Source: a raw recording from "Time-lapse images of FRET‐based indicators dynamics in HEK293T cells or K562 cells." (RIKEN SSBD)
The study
Clustered protocadherins are cell-surface adhesion proteins involved in neuronal self-recognition. The collection tests FRET-based indicators of protocadherin binding between cells, comparing original with optimized linkers and matched with mismatched protocadherin pairs.

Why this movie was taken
It is one of several recordings of the matched γB2-γB2 pair with optimized linkers. Two separately transfected populations of live human HEK293T cells were mixed and imaged 24 h later (Olympus FV1000 confocal, 60x, one plane). One expresses mouse protocadherin γB2 with mTurquoise2 (donor) in EC1, the other γB2 with Venus (acceptor) in EC5; both lack the intracellular domain. Top, cyan: donor, 405 nm excitation. Bottom, yellow: acceptor excited directly at 515 nm, not a FRET channel. Both panels show the same 27.6 x 7.2 µm field (0.046 µm per displayed pixel). 60 frames, about 1.03 s apart, 0 to 60.8 s. Between frames 10 (9.3 s) and 11 (10.4 s), a 515 nm pulse was aimed at an undrawn 2.8 µm circle, 72% from the left and 60% from the top of each panel. Images are lightly smoothed and enlarged, with fixed contrast and no drift or fading correction; the brightest pixels saturate.

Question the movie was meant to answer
Do donor and acceptor intensities change in the targeted circle and elsewhere along the contact after the pulse, and if so how and when?

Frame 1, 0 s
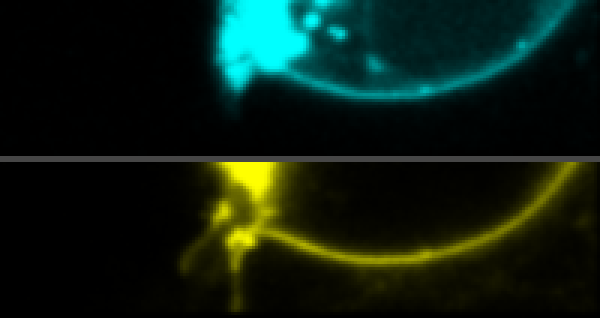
Two HEK293T cells are joined by a contact built from matched protocadherin γB2. From other structural work, γB2 on facing membranes pairs head-to-tail through EC1-EC4, which should bring the donor cell's EC1 mTurquoise2 close to Venus on its partner's EC5. Cis pairing can extend these dimers into a zipper-like array. If the fluorophores are close enough, Venus drains energy from mTurquoise2 by FRET. Destroying Venus locally with the 515 nm pulse should then brighten the donor there, and any later Venus recovery would report how freely γB2 exchanges along the contact.

Before the pulse, the contact is already assembled: donor and acceptor trace the same smooth arc, with the donor cell's faintly labelled interior on its concave side and the Venus cell probably on the other. A small focus enriched in both proteins lies at about the target site. At one end of the arc both signals saturate, probably from heaped or folded contact membrane, perhaps with internal γB2, so changes there will be hard to read. Thin Venus-labelled processes extend beyond it, largely without donor. Donor puncta inside the cell are probably γB2 in secretory or endocytic compartments. Overlap shows co-enrichment at the contact, but does not yet demonstrate FRET.

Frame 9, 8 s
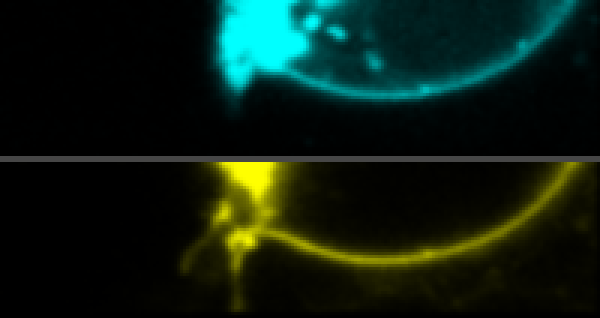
The contact holds its place through these eight seconds before the pulse. The γB2 arc keeps its curvature and position, and the focus shared by donor and acceptor stays at the target site. mTurquoise2 is steady along the unsaturated membrane, while Venus dims by about 0.3% per second, roughly 3% in all. Because the donor does not dim with it, this is probably slow bleaching of Venus by the imaging itself rather than a loss of focus. It is too slow to be confused with a sharp local change, so such a change after the pulse could be attributed to the pulse.

A stable focus fits γB2 held in a trans-bonded, perhaps cis-extended, array, but a fixed membrane fold would look the same. Steady brightness also says nothing about exchange, because molecules could swap places within a uniformly labelled contact without changing the signal. Only a bleached mark can reveal that.

Inside the donor cell, the punctum nearest the arc changes shape slightly and shifts only a fraction of a micrometre, as expected of a confined or tethered compartment; no punctum is seen fusing with the contact or budding from it.

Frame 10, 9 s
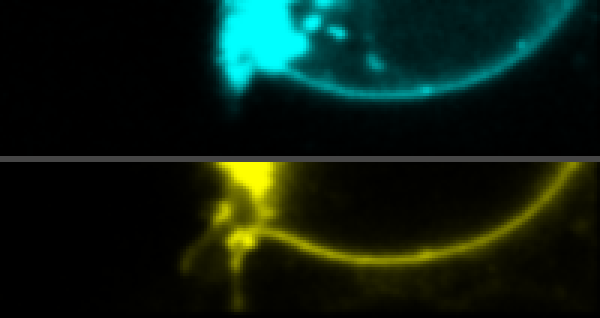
The γB2 contact did not visibly change in this last second before the pulse, so this frame is the baseline for everything that follows. mTurquoise2 and Venus still trace the same arc at about the same brightness, and their shared focus remains at the target site. The punctum near the contact in the donor cell differs only slightly in outline, within the flicker between frames, and so gives no sign of γB2 being delivered or retrieved.

The contact's stillness makes it unlikely that drift or remodelling would mimic a response in the very next frame. If mTurquoise2 is losing energy to Venus across the paired membranes, a Venus loss confined to the circle should come with donor brightening over the same stretch, while the rest of the arc stays as it is here. Venus loss without donor brightening would suggest that little detectable FRET was occurring there.

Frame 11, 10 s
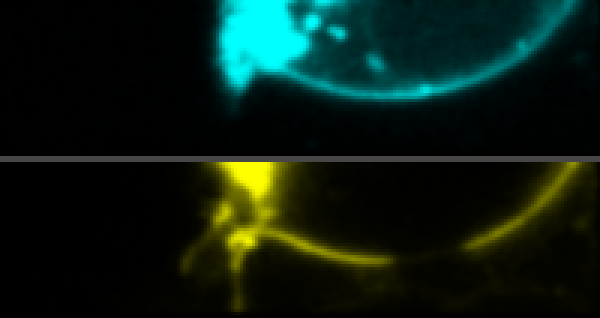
The pulse has destroyed about 90% of the Venus fluorescence on a 3.5 µm stretch of contact, a little longer than the target and including the focus shared with the donor. The γB2 contact itself is still there: mTurquoise2 runs unbroken through the same stretch on an unchanged arc, so the acceptor gap is photobleaching rather than separation of the cells or removal of protein. Venus outside the stretch also drops, by about 6%.

Over the bleached stretch mTurquoise2 brightens by nearly 30%, in about the same proportion at the focus as around it, while the donor farther along the arc stays within 2%. The step far exceeds the frame-to-frame scatter of about 2%. This is the response expected if Venus on the partner cell had been draining donor energy across paired γB2; if it is all relieved FRET, roughly a fifth of the donor's energy was being transferred. Donor arrival is unlikely to produce such a rise within a second. A cyan-emitting Venus photoproduct, or activation of the donor by the pulse as reported for other cyan proteins (10-15% in PMC3072413), could contribute. Neither looks sufficient here: Venus bleached in the partner cell away from the contact is matched by little donor-channel gain, and unpaired donor inside the targeted part of its own cell rises far less than the contact.

The gap's edges are about a micrometre wide at this first frame, set largely by the pulse and optical blur, and give the reference for any later mixing.

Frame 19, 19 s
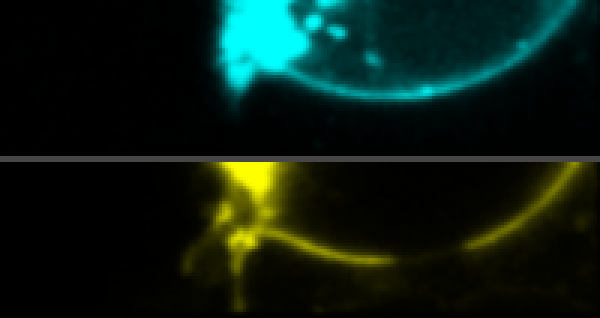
The γB2 array is barely exchanging: nine seconds after the pulse, the Venus gap is still about 3.5 µm wide, with edges no broader than at first and no refilling from the bright contact on either side. Venus inside the gap gains only about two percentage points, from 10% to 12% of its starting level, within three seconds and evenly rather than from the edges, so this is more likely reversible darkening of a few fluorophores than arrival of protein. A single-pass receptor in HEK293 membrane diffuses at about 0.2-0.4 µm²/s (PMC5579168); even at 0.1 µm²/s the edges would have blurred by about a micrometre in this time. Venus-tagged γB2 is therefore largely immobile here, probably held by trans pairing and cis extension. Both constructs lack the intracellular domain, so anchoring through that domain cannot explain it. Removing that domain may even favour order: γB4 without it forms regular zigzag arrays between cells, whereas full-length γB4 does not (PMC11830823).

mTurquoise2 stays about 29% above its starting level over the bleached stretch. Lasting donor brightening alongside lasting acceptor loss fits relief of FRET, though a stable photoproduct would persist too. The donor signal says little about donor mobility, because any mTurquoise2-γB2 entering the gap would also pair with dark Venus and be unquenched. The arc has moved by less than 0.1 µm.

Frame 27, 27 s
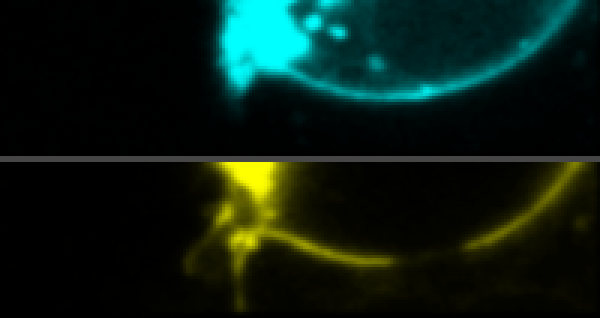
The γB2 contact remains locked in place 17 s after the pulse: the Venus gap keeps its width and edge sharpness, and the faint residue inside it stays near 12% of the starting level. Free diffusion at the rate used earlier would by now have spread Venus almost 2 µm in from each side, refilling about a third of even the gap's centre. Instead the edges have not measurably broadened, which suggests exchange at least tens of times slower. The contact is a sheet, so Venus could also enter from above or below this plane, or by vesicle delivery; neither visibly contributes.

In other work, some YFP darkening reverses spontaneously or under violet light. Here Venus stays dark despite repeated 405 nm excitation, so most of the loss is probably permanent. Venus on the flanking contact is meanwhile fading slowly and evenly, as it was before the pulse, which is bleaching by the imaging rather than loss into the gap.

mTurquoise2 stays raised along the same stretch and focus, still consistent with relieved FRET, without ruling out a stable photoproduct. The donor cell's nearby punctum rounds up slightly but does not reach the contact.

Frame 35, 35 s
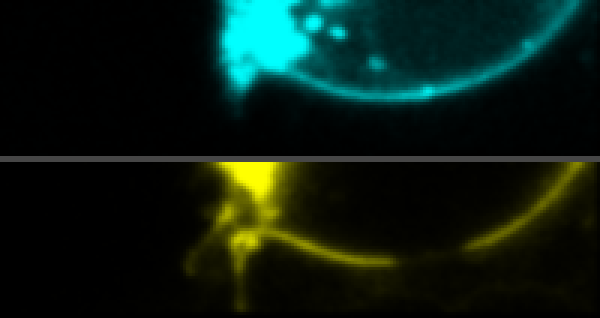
The γB2 contact still shows no exchange 25 s after the pulse: the Venus gap keeps its width and abrupt edges, and its faint residue does not build up. If the edges have blurred by no more than about 0.3 µm, effective diffusion is roughly 0.002 µm²/s or less, which fits γB2 held in a bonded array. The dark Venus is staying in place as well, since its escape would also let bright Venus in.

mTurquoise2 remains raised along the bleached stretch. Its focus looks slightly weaker than at 27 s, but within flicker, so the donor is not being re-quenched, as expected while its partners stay dark.

Beyond the contact, the Venus-labelled processes shift and reshape slightly while they dim. A small spot on the Venus-cell side, near the far end of the arc, also dims in Venus by roughly a third from about 31 s but does not vanish, and it keeps a steady donor-channel signal at the same place. It is therefore probably one compartment carrying both signals, either γB2 complexes taken in by the Venus cell or autofluorescent material, and not a Venus-only vesicle leaving the plane. Membrane around the contact can still move while the paired arc stays put, although process movement does not measure how freely unpaired γB2 diffuses.

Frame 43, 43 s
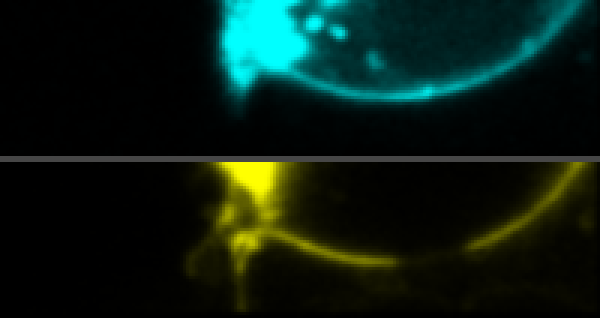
The γB2 contact remains unexchanged 33 s after the pulse. The Venus gap is still about 3.5 µm wide, and the bright Venus on either side has not crept inward. That flanking Venus has dimmed by nearly 20% since the start, but just as much far from the gap as beside it. Dark molecules trading places with bright ones would have dimmed the edges selectively, so the loss is bleaching by the imaging light. If blur is still under about 0.3 µm, the ceiling on effective diffusion falls to roughly 0.0015 µm²/s. This fits a bonded array, but crowding in the contact could also slow γB2, so the movie does not show that pairing alone is responsible.

mTurquoise2 stays raised at the focus and along the bleached stretch, so donor output still follows the loss of acceptor. On the flanks it has crept up by 2-3% as Venus fades, the direction FRET predicts.

Inside the donor cell, the punctum nearest the arc stretches by about 39 s and is still elongated at 43 s, having shifted slightly away from the contact. It is probably a flexing or rotating endosome or carrier, and it delivers nothing visible. The fine Venus-labelled processes beyond the contact also fade and reshape while the paired arc keeps its form.

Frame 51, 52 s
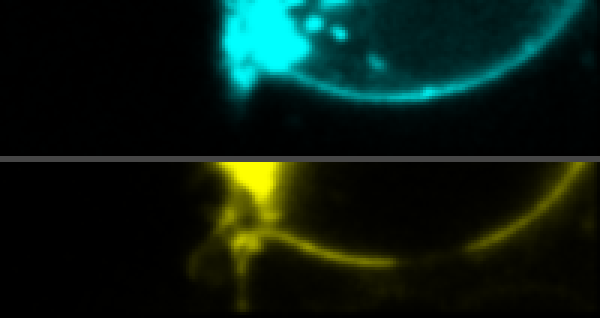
The γB2 contact still shows no measurable exchange 42 s after the pulse. The Venus gap keeps its roughly 3.5 µm width and abrupt edges, and mTurquoise2 stays raised at the focus and along the bleached stretch. The arc has drifted by about 0.2 µm together with the rest of the field, without changing form. If edge blur is still under about 0.3 µm, effective diffusion is no more than roughly 0.001 µm²/s. This does not mean each trans bond lasts that long: γB2 could unbind and rebind within a crowded array without travelling far enough to refill the gap. The flanking Venus has now lost a little over a fifth of its starting signal to imaging.

The donor cell's nearest punctum wobbles between compact and stretched without reaching the contact, which favours a tethered compartment turning or flexing over steady tubulation. A very faint donor-channel spot appears on the Venus-cell side at about 51-52 s. Similar faint spots crossed that side before the pulse and at 22-27 s, so it is not a response to bleaching. It could be internalised γB2, autofluorescence or something entering the plane, and is too weak to interpret.

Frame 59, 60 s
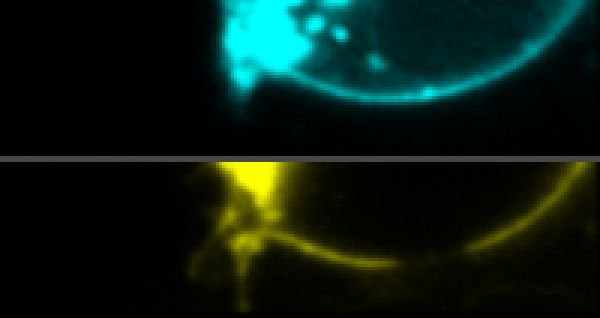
The γB2 contact ends the recording with the bleached patch still in place: 50 s after the pulse, the Venus gap is about 3.5 µm wide with abrupt edges, and mTurquoise2 remains about 30% raised along it. The response was thus a single local step within about a second, then a plateau. This supports FRET across the matched pair and very slow Venus-γB2 exchange. Mobility on the donor side remains untested. Two controls would settle the optics: Venus-γB2 without a donor partner for a photoproduct, and donor-γB2 without an acceptor for direct activation of mTurquoise2 by the pulse.

The faint donor-channel spot on the Venus-cell side now looks like a real object. It moves about half a micrometre away from the contact between 52 and 54 s, is brightest at 54-55 s, and has faded almost to nothing by 59-60 s. It has little or no Venus. It is probably a small vesicle crossing the plane, carrying either mTurquoise2-γB2 taken up from the partner or autofluorescent lysosomal material. Its origin at the contact was not seen. The donor cell's tethered punctum merely flexes.

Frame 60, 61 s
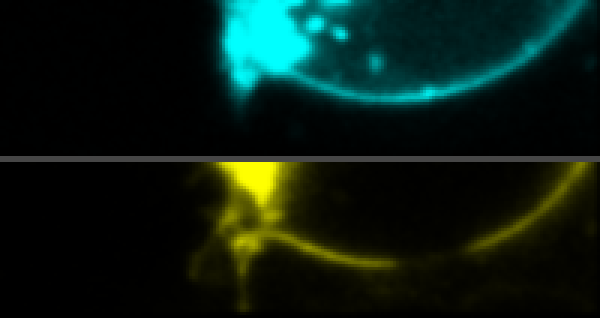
The γB2 contact did not visibly change in this last second. The Venus gap keeps its roughly 3.5 µm width and its edges on either side, and mTurquoise2 still runs unbroken through it with its bright focus in place. The final state is therefore the same plateau reached just after the pulse: acceptor lost locally, donor raised over the same stretch, and no refilling from the flanking contact in about 50 s. That fits a γB2 array that rearranges far more slowly than free membrane protein, but the recording is too short to show whether Venus would eventually recover.

Inside the donor cell, the punctum nearest the arc turns from oblique to upright without approaching the membrane, the same flexing as before. On the Venus-cell side, a trace of the donor-channel spot is still just detectable; it is too weak to tell whether it is leaving the plane.

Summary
ΓB2 on facing HEK293T membranes probably pairs head-to-tail. This would bring EC1 mTurquoise2 close to EC5 Venus, letting Venus quench the donor by FRET. From 0 to 9 s, the contact was already assembled along one smooth arc, with a shared focus at the target; the donor was steady and Venus faded only about 0.3% per second from imaging. At 10 s, the pulse had destroyed about 90% of Venus along 3.5 µm, while mTurquoise2 stayed continuous and brightened by nearly 30%. The membranes therefore remained together, with acceptor lost and the donor probably unquenched. From 10 to 61 s, the system held a plateau: apart from an even gain of about 2 percentage points in the first seconds, Venus did not refill the gap, and the donor stayed raised. Venus-γB2 therefore exchanges very slowly, probably because bonding or crowding confines it.

The contact drifted about 0.2 µm together with most of the field, without changing form. Unbleached Venus had lost about a quarter of its signal by 61 s. Meanwhile, Venus-labelled processes reshaped and donor-cell puncta flexed.

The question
Yes, both intensities change locally, and in opposite directions. Between 9 and 10 s, Venus falls to about 10% of its level in and slightly beyond the circle, while mTurquoise2 rises 28-29% over the same stretch, in similar proportion at the focus. Both changes last to the end: about 12% for Venus and about 32% above baseline for the donor. Elsewhere along the readable contact, Venus drops only about 6% at the pulse, then fades steadily, and the donor creeps up by about 4%. One short stretch a few micrometres along the arc loses a further 13% of Venus at the pulse, for an unknown reason. The saturated end cannot be judged.

The movie answers the intensity question clearly. It supports FRET without proving it. A cyan-emitting Venus photoproduct is an unlikely main cause, because Venus bleached in the partner cell away from the contact gave about a fifth or less of the donor-channel gain per Venus lost. Direct activation of the donor by yellow-exciting light, 10-15% for other cyan proteins (PMC3072413), is also too small, and donor inside the targeted cell rose by less than 10%. In other recordings with similar Venus loss, the rise was about 8-18% in two original-linker contacts and 25-65% in three optimized-linker ones, which fits a dependence on the linkers. No single-label or mismatched control was available to check.

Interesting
1. Venus-γB2 barely exchanges. The gap edges give an effective diffusion of at most about 0.001 µm²/s, against 0.2-0.4 for a receptor in HEK293 membrane (PMC5579168). The construct lacks the intracellular domain, and γB4 without that domain forms ordered arrays that the full-length protein does not (PMC11830823), so extracellular bonding or crowding may hold it. I am confident that exchange is slow, but not of the cause. Compare bleach recovery at contacts, on free membrane and with trans- or cis-interface mutants, and bleach the donor separately.

2. The focus shared by both proteins before the pulse keeps its donor signal throughout. It could be a dense γB2 cluster or a membrane fold. Its persistence is clear, its nature unknown. A membrane dye, z-stacks or electron microscopy would separate these.

3. The Venus-cell side contains donor-channel spots. One near the far end of the arc carries both signals for the whole minute; another, with little or no Venus, moves away from the contact and is brightest at 54-55 s; fainter ones pass even before the pulse. They could be γB2 taken up from the partner cell, or autofluorescence. Confidence is low. Image Venus cells alone, then look for donor-positive vesicles with endosomal markers and endocytosis blocked.

